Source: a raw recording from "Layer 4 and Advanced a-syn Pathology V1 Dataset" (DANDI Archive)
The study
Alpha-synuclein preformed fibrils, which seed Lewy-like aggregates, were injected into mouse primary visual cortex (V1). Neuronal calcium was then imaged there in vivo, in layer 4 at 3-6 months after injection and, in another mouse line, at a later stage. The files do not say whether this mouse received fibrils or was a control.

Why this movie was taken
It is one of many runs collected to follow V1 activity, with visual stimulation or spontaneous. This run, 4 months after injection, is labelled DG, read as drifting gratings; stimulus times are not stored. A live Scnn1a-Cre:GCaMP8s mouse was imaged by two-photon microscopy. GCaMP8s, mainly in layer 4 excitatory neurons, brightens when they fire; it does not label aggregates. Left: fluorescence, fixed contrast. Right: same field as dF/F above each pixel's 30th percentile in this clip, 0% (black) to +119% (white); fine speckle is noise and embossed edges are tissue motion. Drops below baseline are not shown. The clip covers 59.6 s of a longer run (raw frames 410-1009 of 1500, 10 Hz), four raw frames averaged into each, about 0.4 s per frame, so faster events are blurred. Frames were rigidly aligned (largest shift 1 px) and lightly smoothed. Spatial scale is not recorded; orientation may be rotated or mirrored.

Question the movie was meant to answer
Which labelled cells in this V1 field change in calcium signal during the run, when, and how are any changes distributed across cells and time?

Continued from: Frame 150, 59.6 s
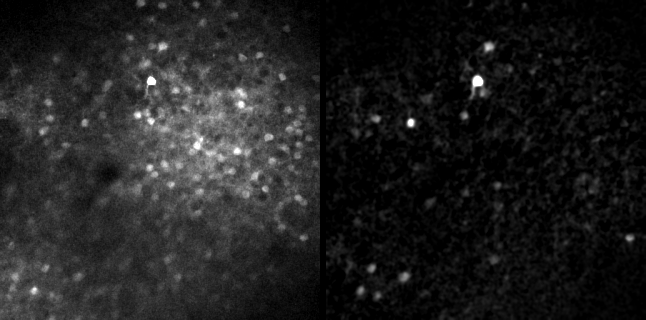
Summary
Layer 4 excitatory neurons in V1 receive thalamic input. When they spike, calcium enters and GCaMP8s brightens; as calcium is cleared, it fades. Over 59.6 s, this field shows sparse, shifting activity. Small sets of somata light up while most neighbours stay near baseline.

Single cells dominate in turn: a far-side neuron (1.2-4.4 s), a central patch neuron (16.8 s), a small-cluster soma (18.4-19.6 s), a solitary neuron (20.4-20.8 s) and an uppermost neuron (24.8-25.6 s). A quiet stretch follows from 28.8 s. Later responses include more seconds-long ones: the far-upper-corner neuron is high from 36.4 s and still up at 46.4 s, and the upper-patch neuron is near double its baseline by 51.2 s and stays strong to the end. These probably reflect sustained or repeated spiking.

Broad, brief rises occur near 8.0, 22.4, 34.0 and 42.4 s. Many somata brighten with the neuropil and almost none dim, so shared input is plausible; a field-wide brightness change could add. Slight tissue movement accompanies the rises at 8.4 and 42.4 s. A lasting change in tissue texture at about 46-49 s probably marks a small shift of plane.

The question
The movie answers this partly. It shows which cells change and roughly when: dozens of somata respond across the patch, its margins, the isolated neurons and the small cluster, mostly at staggered times. At 16.8 s one central neuron dominates; at 25.6 s the leading cells are at the upper edge and margins; at 41.6 s a few cells stay up across a dim field; at 59.6 s the upper-patch and isolated neurons dominate while small-cluster cells are up. Adjoining cells diverge at 26.0-26.4 s.

Synchrony is only partly resolved: at 22.4 s cells and neuropil rise together without detectable movement, but shared firing cannot be fully separated from a brightness change. The plane shift makes signal levels before and after 47 s hard to compare. Exact onsets are blurred to 0.4 s, and weak or suppressed responses are hidden. Tuning and any synuclein effect cannot be judged.

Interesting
1. Some neurons respond again after a pause: the cell beside the solitary neuron at 22.4 and 34.4 s, and the neuron beside the gap at 26.4, 33.2-34.4 and 44.8 s. This could mean a preferred grating returned, or spontaneous bursting. Recurrence is fairly certain, its cause unknown. Aligning the full 150 s run to stimulus times, with grey-screen controls, would test this.

2. The upper-patch neuron brightens from 49.6 s and its process appears with it by 50.8 s. The soma then stays high, while the process waxes and wanes. Spikes invading a dendrite, or local dendritic calcium entry, could explain it. I am moderately confident that calcium contributes; the plane shift shortly before, and overlapping neuropil, could also affect the process. Fast multi-plane imaging with a calcium-independent red marker would separate these.

3. The diffuse signal fluctuates more here (standard deviation about 7%) than in a spontaneous run of the same mouse (about 3%), and in a grating run from another mouse it recurs about every 4 s. In layer 2/3 of mouse V1, neuropil responds reliably to moving gratings [PMC5519560]. Visual drive or arousal could therefore cause these rises, although no regular cycle is evident here. My confidence in a neural component is moderate. Stimulus times, pupil and locomotion records, plus the same red reference, would help decide.

